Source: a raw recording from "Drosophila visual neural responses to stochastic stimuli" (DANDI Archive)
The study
The authors image neurons of the motion-detection circuit in the optic lobe of living fruit flies shown visual stimuli. They alter ion channel expression in single cell types to ask how the timing of excitatory and inhibitory inputs sets the speed tuning of motion detection.

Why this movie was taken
It is one of many recordings, from control and manipulated flies, collected to measure visual responses of individual cell types; it was not chosen for what it shows. This female fly overexpresses the potassium channel slowpoke in Mi1, an excitatory medulla input to the direction-selective T4 cells. Single panel: two-photon fluorescence (930 nm) of GCaMP6f in Mi1, brighter when calcium rises. Clip of 195 frames, 0 to 59.69 s, about 0.31 s apart, each averaging 4 raw frames, so faster changes are blurred. Times assume 13 Hz; a series header says 3 Hz, taken to be an error. What was shown during the clip, and when, is not stored. Horizontal stripes or uniform flicker are probably stray stimulus light. Stored frames appear motion-corrected, which can leave black margins and jumps; bleaching is uncorrected. Light smoothing, fixed contrast; scale and orientation unknown.

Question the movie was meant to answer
Does Mi1 calcium fluorescence change during the clip, and if so where, when and how uniformly?

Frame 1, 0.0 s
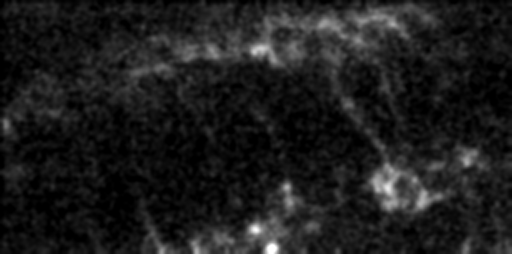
Mi1 neurons repeat once per column across the medulla, each carrying the signal from one point in visual space. In other work, L1 hyperpolarizes when light increases and releases less glutamate, and Mi1 depolarizes; the sign change depends on both glutamate-gated and GABA-gated inhibition, not on the L1 synapse alone (PMC6845231). Calcium then enters its terminals, and acetylcholine probably excites T4 dendrites in layer M10 (PMC5435463). T4 compares this input with differently timed neighbouring inputs to compute direction. Here Mi1 carries extra slowpoke, a potassium channel opened by depolarization and calcium together. It would probably hasten repolarization and shorten the calcium response, which could shift T4's speed tuning.

Mi1 normally arborizes in M1, M5 and M9-10, joined by a thin neurite. That fits the curved band of labelled processes, probably one arbor layer, and the slender fibres leaving it to cross a dark gap toward brighter clusters. The orientation is unknown, so I cannot say which layer is which. The ring with a dark centre, met by one fibre, could be arbor surrounding unlabelled processes, or a cell body whose nucleus excludes GCaMP6f.

GCaMP6f signal is modest and patchy now, strongest in the ring, a few puncta and parts of the band. One frame cannot separate resting calcium from a response, since expression and the plane of section also set brightness; later frames must show which arbors change, and whether together.

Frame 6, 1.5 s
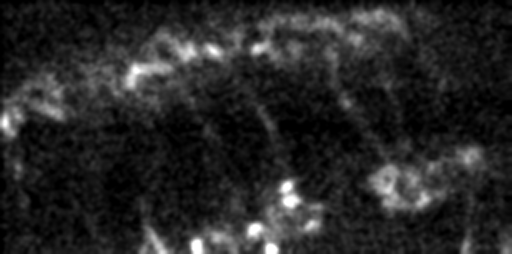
Calcium is probably rising in one set of Mi1 columns while their neighbours stay flat or fall back. After a brief dimming at 0.3 s of the ring and the band above it, which the deep clusters and the far end of the band do not share, GCaMP6f brightens over about a second in the band segments on the side away from the ring and in the puncta of the middle deep cluster. The thin neurite leading toward that cluster brightens too, as expected if depolarization reaches both arbors of the same cells. The band above the ring peaks near 0.9 s and then falls back with its connecting fibre, while the ring itself ends near its starting level.

This unevenness argues against a stray-light or gain change. It fits columns viewing different points in space, perhaps driven by local light increments, though the stimulus is unknown. A slight shift in focus could also brighten some fibres and dim others, so repetition is needed. The ring now shows several small loops continuous with neighbouring processes, which favours arbor over a cell body.

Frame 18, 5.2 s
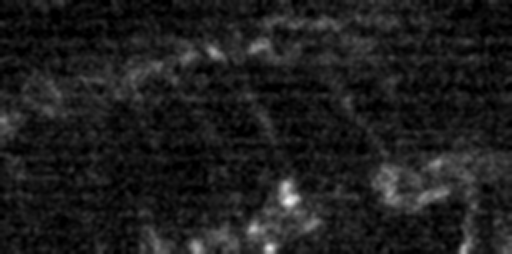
Mi1 calcium probably stays raised along the band for several seconds, with smaller rises and falls in separate groups of columns, and then drops across nearly all of it. The ring and the band above it fade by 2.2 s, while the far segments and the middle deep puncta stay bright. Everything brightens at 3.1 s together with the background, so part of that step is stray light; but at 3.4 s, with the background back down, the ring, the overlying band, the fibre joining them and the process beyond the ring are still brighter than before, and they dim by 4.0 s. This suggests these parts belong to the same few cells. At 4.3 s a band segment away from the ring brightens with its own fibre and stays raised at 4.6 s, while the ring stays dim.

By 5.2 s most of the band has fallen to its lowest level of this interval, though the deep puncta persist, perhaps from high expression or resting calcium. Faint stripes appear from 4.3 s, just before this fall. The mean background barely changes, so lost stray light cannot explain the dimming; a stimulus change that withdraws excitation could, but stimulus timing is missing. A focus shift could contribute, since the ring's outline also changes. Without a control, none of these durations can be credited to slowpoke.

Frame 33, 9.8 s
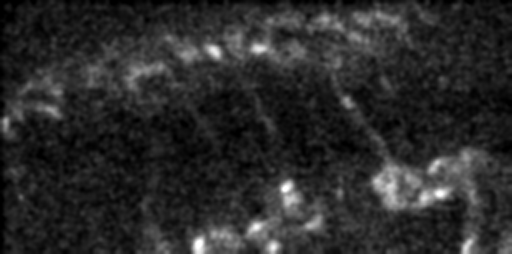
Mi1 calcium probably rises first in the ring's cells, then across most imaged columns. The band and the ring are dim at 6.2 s. From 6.5 s the ring, its fibre and the process beyond it brighten, reaching their brightest at about 8.3 s and weakening by 9.2 s. Meanwhile the band stays dim and the middle deep puncta weaken, so a common gain change cannot explain this rise, which lasts two to three seconds.

The ring and fibre brighten here without much of the overlying band, which weakens my claim that they all belong to the same cells; separate calcium dynamics in each arbor are another possibility.

Stripes accompany the band's whole dim period. As they vanish near 9.5 s, the band, the ring and many deep puncta brighten together within about a third of a second, roughly doubling the band's signal, while the mean background of the gap between layers hardly changes. The band thus fell just after the stripes appeared and rose just as they went, as if two stimulus phases drive these columns differently. A light increment spanning many columns could cause the rise, but so could a focus shift. The steady background makes added stray light an unlikely cause.

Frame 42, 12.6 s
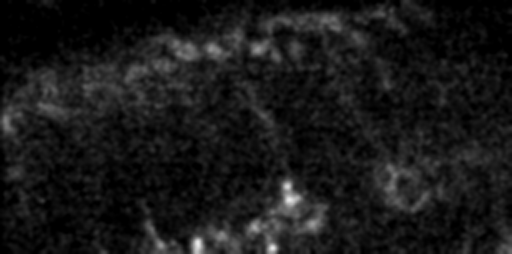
Calcium probably falls quickly in the ring's cells while other Mi1 columns stay active longer, so the broad rise at 9.8 s does not end uniformly. The ring, its fibre and the process beyond it lose much of their GCaMP6f signal by 10.5 s, recover slightly at 11.1 s, then fade to a thin outline by 12.6 s. The band declines later, mainly after 11.7 s. The middle fibre and its deep puncta remain visible throughout, consistent with calcium staying higher in those cells.

Calcium extrusion and buffering after repolarization could produce this decay, and extra slowpoke might hasten the repolarization, but without a control I cannot tell. Movement is a serious rival: as the ring dims, a neurite near another deep cluster becomes distinct and persists, and the ring's outline changes. Both suggest a shifted plane of section, so my reading of the 9.8 s peak as calcium is less secure. The background above the band also darkens at 12.3–12.6 s, so some late dimming may be lost stray light.

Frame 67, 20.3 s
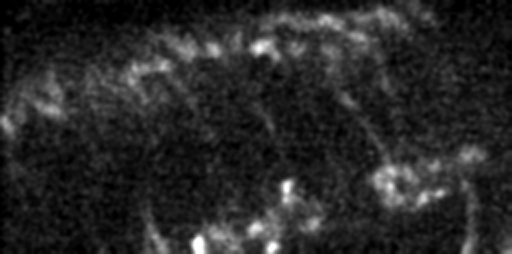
Calcium probably rises in the ring's cells while most of the band falls, then recovers across both. The band and middle deep puncta brighten at 13.8 s with a brighter background, so partly through stray light. Stripes return at 14.5 s, and the band fades over the next two seconds. The ring, its fibre and the process beyond it brighten most clearly from 16.6 s and stay high, though unsteadily, to about 19 s, strongest near 17.8 and 18.8 s. Around 17.5–18.8 s the loop at the far end of the band and a deep fibre near it brighten as well, so the ring's cells are not the only ones active. At 19.4 s the ring has dropped and the band and middle puncta are at their dimmest; the stripes end, and by 20.3 s all have returned. Ring first, then a broad rise as stripes vanish, repeats the 6.5–9.8 s sequence. A recurring stimulus reaching columns differently could do this, but two instances cannot establish it.

Movement remains a rival, since the ring fills in at 15.1 s and a neurite continuing past it becomes distinct by 17.8 s. If real, this elevation of more than two seconds shows that extra slowpoke does not limit every Mi1 response to a brief pulse, although slow GCaMP6f decay and a sustained stimulus could prolong it.

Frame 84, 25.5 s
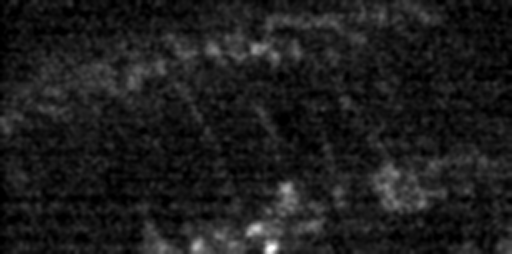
Mi1 calcium probably falls in the ring's cells before it falls in the middle of the band, the same order as the decline from 9.8 to 12.6 s. The ring and the process beyond it weaken overall from about 21 s and are dim by 24.0 s. The mid-band segments stay bright through 24.3 s and are still clear at 24.6 s, then fade steeply to 25.5 s. Columns receiving different input could hold calcium for different times.

A dip between 21.5 and 22.2 s and a rebound by 22.8 s interrupt this. The background dips and rebounds too, so part is stray light; a brief pause in depolarization or brain movement could add to it. The middle deep puncta rebound with the mid-band, so these two arbors, perhaps of the same cells, behave alike here.

Stripes return at 24.6 s and the band collapses within a second of them, as it did near 5 s. The mean background does not fall with it, so lost stray light cannot explain the collapse; a stimulus phase that gives these columns less excitation could. The ring's outline keeps changing, and at 25.5 s a faint neurite appears between the middle cluster and the ring, so movement may contribute. The decay order cannot be credited to slowpoke.

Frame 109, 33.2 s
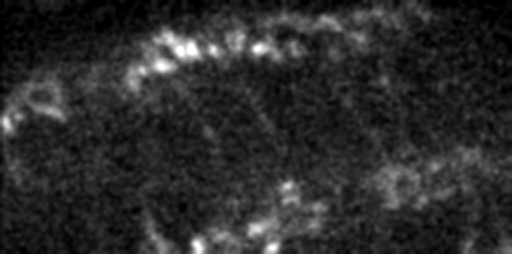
Mi1 calcium probably surges first in the ring's cells, then in the columns of the band, the third such sequence. From 26.8 to 27.4 s the ring, its fibre and the process curving away beyond it are among the brightest parts, while the band stays weak under stripes. They fade by 28.0 s and weaken further by 29.5 s. The band is dimmest at 28.0 s and begins to recover at 29.8 s, one step after the stripes go. It brightens broadly by 30.8 s, dips at 31.1 and 32.0 s, then brightens most by 33.2 s in the segment away from the ring, alongside a loop-shaped arbor at the far end.

The ring stays well below its surge during the band's rise, so the second phase need not raise every column equally. For the third time the band recovers as stripes end, about 10 s after the last, which favours a stimulus alternating between two phases, one exciting most of the band and the other mainly the ring's cells.

The opposed changes exclude uniform gain, and the background is nearly the same in both phases, although it is brighter at 33.2 s and adds to that peak. Movement remains possible: another fibre near the ring appears at 30.8–32.0 s.

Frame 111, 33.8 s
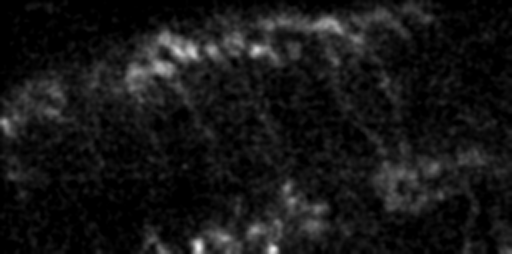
Calcium probably begins to fall in the Mi1 columns that led the last rise, while columns above the ring hold or gain slightly. The band segments away from the ring stay near their peak through 33.5 s, then GCaMP6f dims clearly by 33.8 s, and the loop-shaped arbor at the far end fades with them. The band above the ring keeps its signal and brightens at one spot, so a uniform loss cannot explain the whole change. Repolarization, followed by calcium extrusion, could produce this drop, but one step does not establish a decay rate or an effect of slowpoke.

The gap between layers also darkens at 33.8 s, so some lost signal is probably stray light, though the brightest arbors lose more than the gap. Movement remains a strong rival: thin neurites joining the band to the ring emerge at 33.5–33.8 s without a matching surge in the ring, and the loop loses its outline.

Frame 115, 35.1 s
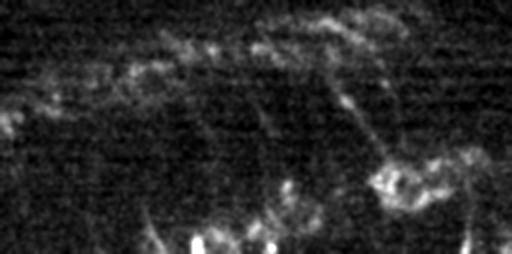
Calcium probably surges again in the ring's cells while it falls in the Mi1 columns away from the ring. The ring is faintest at 33.8–34.2 s, then its arbor, connecting fibre and the process beyond it gain GCaMP6f signal at each step to 35.1 s. A varicosity on the fibre brightens with the ring from 34.5 s, and this time the band above the ring brightens too, so depolarization probably reaches all of these parts, though this sampling cannot show which leads. The band away from the ring rebounds only partly at 34.5 s and then fades further, never regaining its level of 33.2 s, so the fall that began at 33.8 s continues.

This is a fourth ring rise, about 8 to 9 s after the last, which strengthens the case for a recurring stimulus, or a recurring movement. Stripes return at 34.5 s, again about 10 s after their last return. The background gains a little from its low at 33.8 s, but far less than the ring does, and the far band dims regardless. A focus shift remains a rival, because neurites beside the ring and deep clusters sharpen and the fading band takes on a loop-shaped outline.

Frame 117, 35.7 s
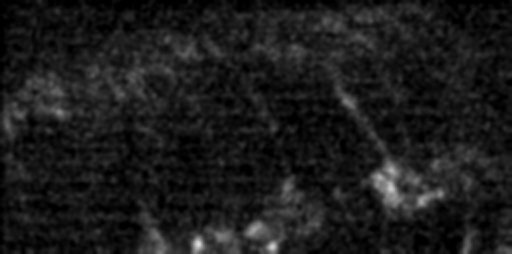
Calcium probably falls across most Mi1 columns, with the ring's cells holding out longest. This reverses the order of the 25 s decline, in which the ring faded before the band. The band, including the segments above the ring, and the process beyond the ring are already dimmer at 35.4 s, while the ring stays bright. By 35.7 s the ring has weakened too, mostly on the side away from its fibre, and the fibre persists as a thin line. Because the process beyond fades before the ring, it may belong to neighbouring cells rather than to the ring's cells, as I had assumed.

Closing calcium channels followed by extrusion could contribute, but a near-simultaneous loss this fast, close to GCaMP6f's own decay time, may include a focus shift as well. The ring's outline breaks open, and one deep punctum becomes rounder and clearer while its neighbours dim. Stripes persist through this fall, which comes about a second after they returned, as the band's earlier falls near 5 and 25 s did. The background loses only a little, so stray light explains a small part at most. No effect of slowpoke can be read from this decay.

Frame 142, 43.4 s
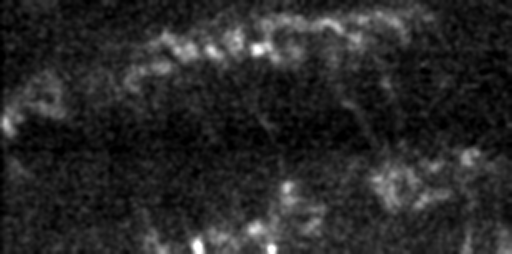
Calcium probably rises in the ring's cells and then in the band's Mi1 columns, a fourth pass through this order. The ring, its fibre, and the process and neurite beyond it regain GCaMP6f signal from 36.0 s and peak near 36.6 s, so the weakening I reported at 35.7 s was only a brief dip. The ring stays bright at 38.2 s while the band remains weak under stripes.

By 39.4 s nearly every arbor has dimmed, including the persistent deep puncta. A shared fall in excitatory drive could do this, but so could a focus shift. As the stripes end, the band recovers in one step at 39.7 s, is brightest near 42.2 s and is bright again at 43.4 s, with the middle deep puncta returning alongside. Dips at 41.8 and 42.8 s interrupt it, the second with a very dark background. The ring recovers only partly, again arguing against uniform gain.

Stripes have now ended at about 10 s intervals four times, each time with the band's return, which favours a periodic stimulus over spontaneous activity or movement. The average background is little changed across the step, so stray light is unlikely to explain it. Movement may still contribute: a second neurite beside the ring's fibre emerges at 42.2 s.

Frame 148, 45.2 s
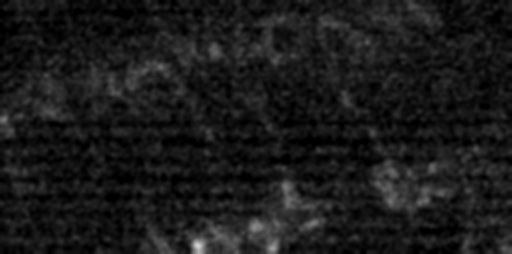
Calcium probably rises briefly in the ring's cells while the band's Mi1 columns are still active, then falls across nearly all imaged columns. The ring, its fibre and the process beyond it brighten most at 44.3 s. By 44.6 s the band has begun to dim while those parts stay bright; by 44.9 s almost everything has collapsed, and at 45.2 s only traces of the band remain. The ring's outline and the deepest puncta persist, dimmer.

Here the ring's peak follows the band's rise, so "ring first, then band" is not a fixed order. Still, it comes about 9 s after the 35.1 s surge, in keeping with a recurring drive.

Stripes return as the arbors fade, as near 25 and 35 s. If they are stray stimulus light, they may mark a stimulus phase that withdraws excitation from these ON cells, though this is a guess. Movement remains a rival: interlayer neurites fade and reappear between 43.7 and 44.6 s, and the fading band shows new loop outlines. The drop is again close to GCaMP6f's own decay time, so it says nothing about slowpoke.

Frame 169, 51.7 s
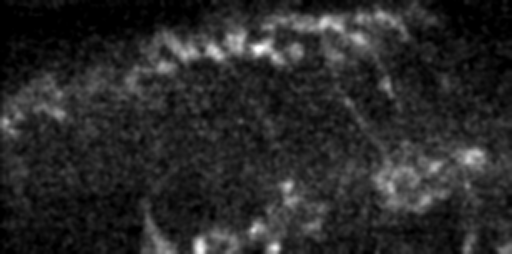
Mi1 calcium probably surges in the ring's cells, then rises across the band's columns, repeating the usual order. Nearly all arbors remain dim at 46.2 s. By 47.4 s the ring, its fibre and the process curving away beyond it brighten strongly, while the band gains less; the ring is weaker by 48.6 s and partly recovers at 49.2 s. The mid-band and the segment further from the ring lead from 49.8 s, with deep puncta alongside, and by 51.7 s the segments above the ring have joined, with a second fibre and its varicosity.

The band again stays low while stripes last and climbs within a step of their end near 49.5 s, the fifth such return at about 10 s spacing. This supports a recurring drive better than the ring does: its surges at 44.3 and 47.4 s are too close for the single 9 s rhythm I proposed. The mean background changes little between phases, so stray light cannot explain the band's rise, although a brighter background at 51.7 s adds to the signal there. The ring's surge during stripes weakens my guess that this phase withdraws excitation from all these cells.

Movement may still contribute: a margin appears at 47.4 s, deep puncta brighten with the ring, and a new bright spot lies beyond the ring at 51.7 s.

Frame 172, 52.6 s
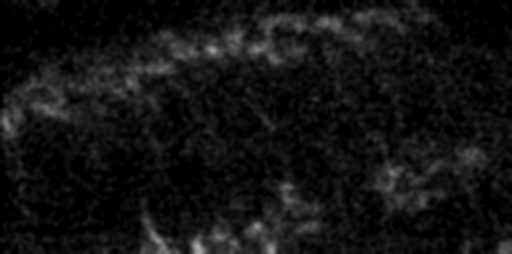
Calcium probably falls across nearly all imaged Mi1 columns, interrupting or ending the broad rise, with the ring's cells dropping first. The ring, both fibres and the varicosity lose much of their GCaMP6f signal by 52.0 s, and parts of the ring return at 52.3 s before fading again. The brightest mid-band spot and the arbor beyond the ring last until 52.3 s, then collapse by 52.6 s. The far end of the band changes least, so those columns may keep their calcium longer. Withdrawal of excitation followed by extrusion could produce this, but no stripes return here, unlike the band's falls near 25, 35 and 45 s, so it need not mark the same change of stimulus.

The gap between layers also darkens in steps, so some of the loss is probably uniform stray light, although the arbors lose more than the gap. Movement remains a rival: the ring blurs and re-forms, and thin neurites below the band appear at 52.3 s as others vanish. The stepwise fall gives no decay rate attributable to slowpoke.

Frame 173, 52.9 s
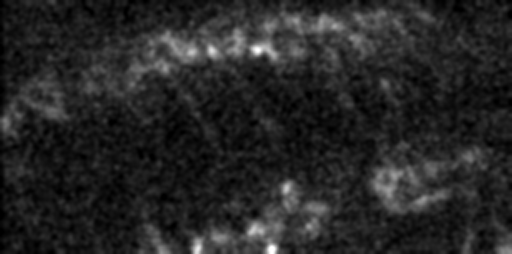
Calcium probably rebounds in the mid-band Mi1 columns and, more modestly, in the ring's cells, while columns at the far end of the band stay flat or fall. Several mid-band puncta gain GCaMP6f signal within one step, most strongly a spot nearer the ring, and the ring, its neighbouring process and some deep puncta brighten too. Renewed depolarization could reopen calcium channels this quickly, so the collapse at 52.6 s was probably a brief dip within the broad rise.

The gap and the tissue outside the band also brighten, so stray light probably returns and adds to every arbor. It cannot explain all of the gain, because the mid-band spots rise well above the background and the far end does not follow. Movement remains a strong rival: one thin interlayer neurite fades as another appears nearby, and the deep fibre at the edge weakens. A single step says nothing about slowpoke.

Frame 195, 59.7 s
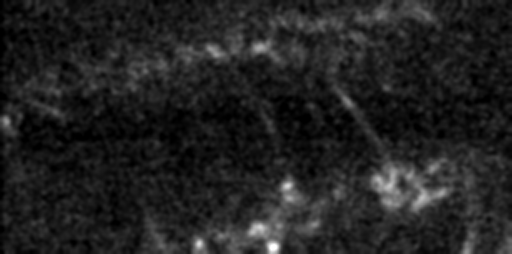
Mi1 calcium probably stays high in the band and peaks late in the far-end columns, then falls almost everywhere before the ring's cells surge under stripes. At 53.2–53.5 s the ring, its fibre and the band above it brighten strongly together, then dip at 53.8 s; at 54.2 s the mid-band spots remain bright and the far-end loop has brightened, so those columns lag. Stripes return at 54.5 s and by 55.1 s nearly all arbors collapse. The ring, its fibre and the processes beyond it brighten by 56.0 s while the band stays weak; the ring then fluctuates, dims by 58.5–59.1 s, and by 59.7 s it recovers with a few band spots as stripes fade.

Broad collapses near 5, 15, 25, 35, 45 and 55 s each follow the start of stripes and precede a ring surge by one to two seconds, and the band returned each time stripes ended. This favours a stimulus with two phases of about 5 s each, repeating every 10 s. Extra ring rises, as at 44.3 and 53.2 s, occur outside the stripes, so the ring is not simply opposite to the band.

The two phases have nearly the same mean background, so stray light cannot explain the alternation. Movement may add to single events, since a thin neurite replaces the far-end loop. Calcium thus probably changes unevenly across columns, but slowpoke's effect needs controls and stimulus timing.

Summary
Mi1 neurons relay light increments column by column through the medulla to T4. In other work, L1 and GABAergic inhibition together give Mi1 its response to brightening (PMC6845231); calcium enters its terminals, and acetylcholine probably excites T4. Extra slowpoke should hasten repolarization. Here calcium probably alternated between two states of about 5 s each, repeating every 10 s for the whole clip. Most of the band was high when stripes were absent, fell by a third or more within about a second of each stripe onset (near 4.3, 14.5, 24.6, 34.5, 44.6 and 54.5 s; more slowly after 14.5 s), and rose again within a step or two of each stripe end. The ring-shaped arbor and its fibre surged mostly during stripes, near 8.3, 17.8–18.8, 27, 35–37, 47.4 and 56 s, but also with the band near 3.1, 44.3 and 53.2 s. The mean background hardly differed between the two states, so the stripes mark a change in the timing of the light more than in its amount. Band signals lasted several seconds, so extra slowpoke does not limit every response to a brief pulse. Shared jumps from one frame to the next, some with the background, make single-step events less certain than the cycle.

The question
The movie answers yes for change, and partly for cause. GCaMP6f fluorescence changes in most arbors, unevenly and periodically. The band follows a 10 s cycle; the ring partly opposes it, and the middle deep puncta follow it weakly. At 33.8 s the band is bright and the ring dim; at 27 s the ring is bright and the band dim. Opposed changes exclude uniform gain or bleaching as the sole cause. Sideways movement stays small, and a focus shift would have to keep step with the stimulus light to produce the cycle, so a visually driven calcium change is the likelier reading, though neurites appear and vanish and depth was not measured. One control Mi1 fly recorded with similar stripes also dims during them in both visible arbor layers, so the alternation does not need extra slowpoke; another control clip shows no such cycle. What the stripe phase displayed is unknown, and slowpoke's effect cannot be measured from single flies.

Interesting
First, the ring's cells often rise two to four seconds after stripes begin, when most of the band is low. Their columns could view a different part of the stimulus, or prefer its other phase. Another slowpoke fly also has one cell brighter during stripes while its band dims. I am fairly sure of the order, less of its cause. Mapping receptive fields with timed stimuli, alongside volumetric imaging and a calcium-insensitive red marker, would test it.

Second, the ring sometimes brightens with its fibre and a varicosity but with little of the overlying band, and at 35.1 and 53.2 s with it. Calcium could be regulated separately within one Mi1 cell, or the band there could belong to other cells. Confidence is low; sparse labelling and simultaneous imaging of both arbors would test it.

Third, some deep puncta stay visible through the collapses. They could hold more resting calcium or simply more GCaMP6f. I am fairly sure they persist, unsure why; a ratiometric or lifetime calcium measurement would distinguish these, and comparison with control flies would test whether slowpoke contributes.

